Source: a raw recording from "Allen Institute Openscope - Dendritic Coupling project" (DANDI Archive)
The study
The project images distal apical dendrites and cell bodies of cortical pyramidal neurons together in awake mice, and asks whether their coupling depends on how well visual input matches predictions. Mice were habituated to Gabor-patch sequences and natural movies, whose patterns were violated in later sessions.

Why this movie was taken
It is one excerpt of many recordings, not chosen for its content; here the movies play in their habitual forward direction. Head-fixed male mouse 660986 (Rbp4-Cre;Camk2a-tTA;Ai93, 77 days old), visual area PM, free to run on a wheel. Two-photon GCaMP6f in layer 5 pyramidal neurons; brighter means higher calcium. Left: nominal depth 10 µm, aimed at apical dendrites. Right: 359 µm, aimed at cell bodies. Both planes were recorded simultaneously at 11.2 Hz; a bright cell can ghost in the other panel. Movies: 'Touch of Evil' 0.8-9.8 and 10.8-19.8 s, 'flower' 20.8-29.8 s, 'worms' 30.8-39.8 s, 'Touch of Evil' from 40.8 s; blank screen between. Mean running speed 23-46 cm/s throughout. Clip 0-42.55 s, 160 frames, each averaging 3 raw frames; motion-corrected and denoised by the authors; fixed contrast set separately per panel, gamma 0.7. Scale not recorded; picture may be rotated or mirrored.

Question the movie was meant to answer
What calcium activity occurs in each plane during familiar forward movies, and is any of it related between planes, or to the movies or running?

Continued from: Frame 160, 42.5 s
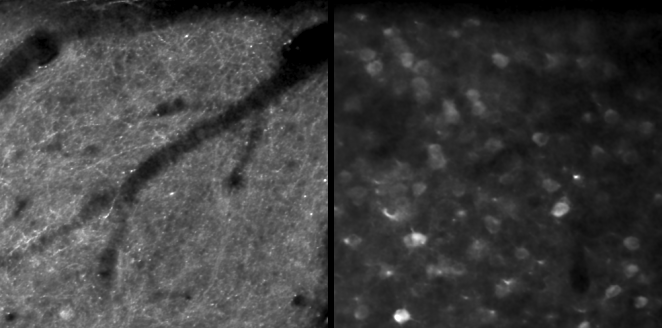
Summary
Layer 5 pyramidal neurons turn synaptic drive into spike bursts. Back-propagating spikes or local dendritic spikes can load their apical tufts with calcium. During steady running, PM activity came as brief volleys separated by sparse firing. Strong somatic bursts and widespread tuft filling followed each "Touch of Evil" onset (by 1.3, 11.8 and 41.5 s) and the "flower" onset (21.4 s). "Worms" drew a later, weaker response, with somata from 31.3 s and tufts peaking at 32.1 s. Within roughly a second of the strong onsets, activity passed to other somata and tufts.

Large tuft events also arose mid-movie, notably at 18.5, 23.5, 24.9, 29.7 and 35.3 s. Tufts usually cleared before somata, probably because thin dendrites extrude calcium faster or somata kept firing. Blanks were mostly quiet, apart from decaying calcium and somatic firing at 40.1-40.7 s.

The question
The movie answers much of it. The planes are clearly related: their active fractions rise and fall together (correlation 0.82 overall, 0.72 with the onset periods removed), although ghosts add a little to this. The coupling is not complete, since somata fired at 40.1-40.7 s without visible tuft loading. In V1, about 40% of layer 5 somatic events fade before reaching the distal tuft, while nearly all tuft events have a somatic partner (PMC6974354).

Activity is related to the movies, and not only to their onsets. In the two full "Touch of Evil" showings, deep spots active in both had a median correlation of 0.79, against -0.11 to 0.39 between different films. Beyond 2.4 s, 14 of 32 somatic peaks recurred within 0.45 s in the repeat, against 4 and 0 in the other films. Onset tuft patterns correlated at 0.41-0.52 between "Touch of Evil" onsets and 0.06-0.12 between films. This rests on one animal and one fully repeated film.

Running explains little here: speed in 2.1 s steps did not rise with activity in either plane (correlation about -0.2). The mouse never stopped, so a steady effect of running remains untested in this clip. In another recording of this mouse two days later, a "worms" onset drew a volley at rest while two "flower" onsets did not, so running is not required.

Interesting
1. Movie content seems to choose the cells and their order. One edge soma fires 0.5-0.7, 2.6-2.7 and 5.3-5.4 s into both full "Touch of Evil" showings, and another about 9 s in. Precisely timed episodes are known in V1 during repeated films (PMC8397750). A handover after about a second occurs in both strong films, so adaptation or inhibition may set the pace. Confidence is moderate to high for the repetition, low for the cause. Many repeats in shuffled order, with interneuron silencing, would test it.

2. A dendrite-filled soma within the broad overlapping pair leads all three "Touch of Evil" onsets but not "flower" or "worms". A soma near the lower edge joins "flower" and later "Touch of Evil" volleys. Some neurons may signal a scene and others a wider range of onsets. Confidence is moderate for the first; single-cell traces over more films would test both.

3. Some tufts can be matched to deep structures by timing. A branched arbor and one compact deep point rose together at 12.8, 23.5 and 29.7 s, in two films and with no other strong event in either; the pairing learned from the first event predicted the rest (correlation 0.92). The dendrite-filled soma and a straight branch beside the corner vessel rose together at 1.3, 11.5, 15.3 and 41.5 s, yet the soma stayed bright after the branch cleared at 15.8 s. Each is probably one neuron. Confidence is moderate to high for the arbor, moderate for the branch, and low for the single pairings at 18.5 and 24.4 s, which involve different cells. Tracing through a z-stack would establish identity; faster imaging of matched pairs would then measure coupling.

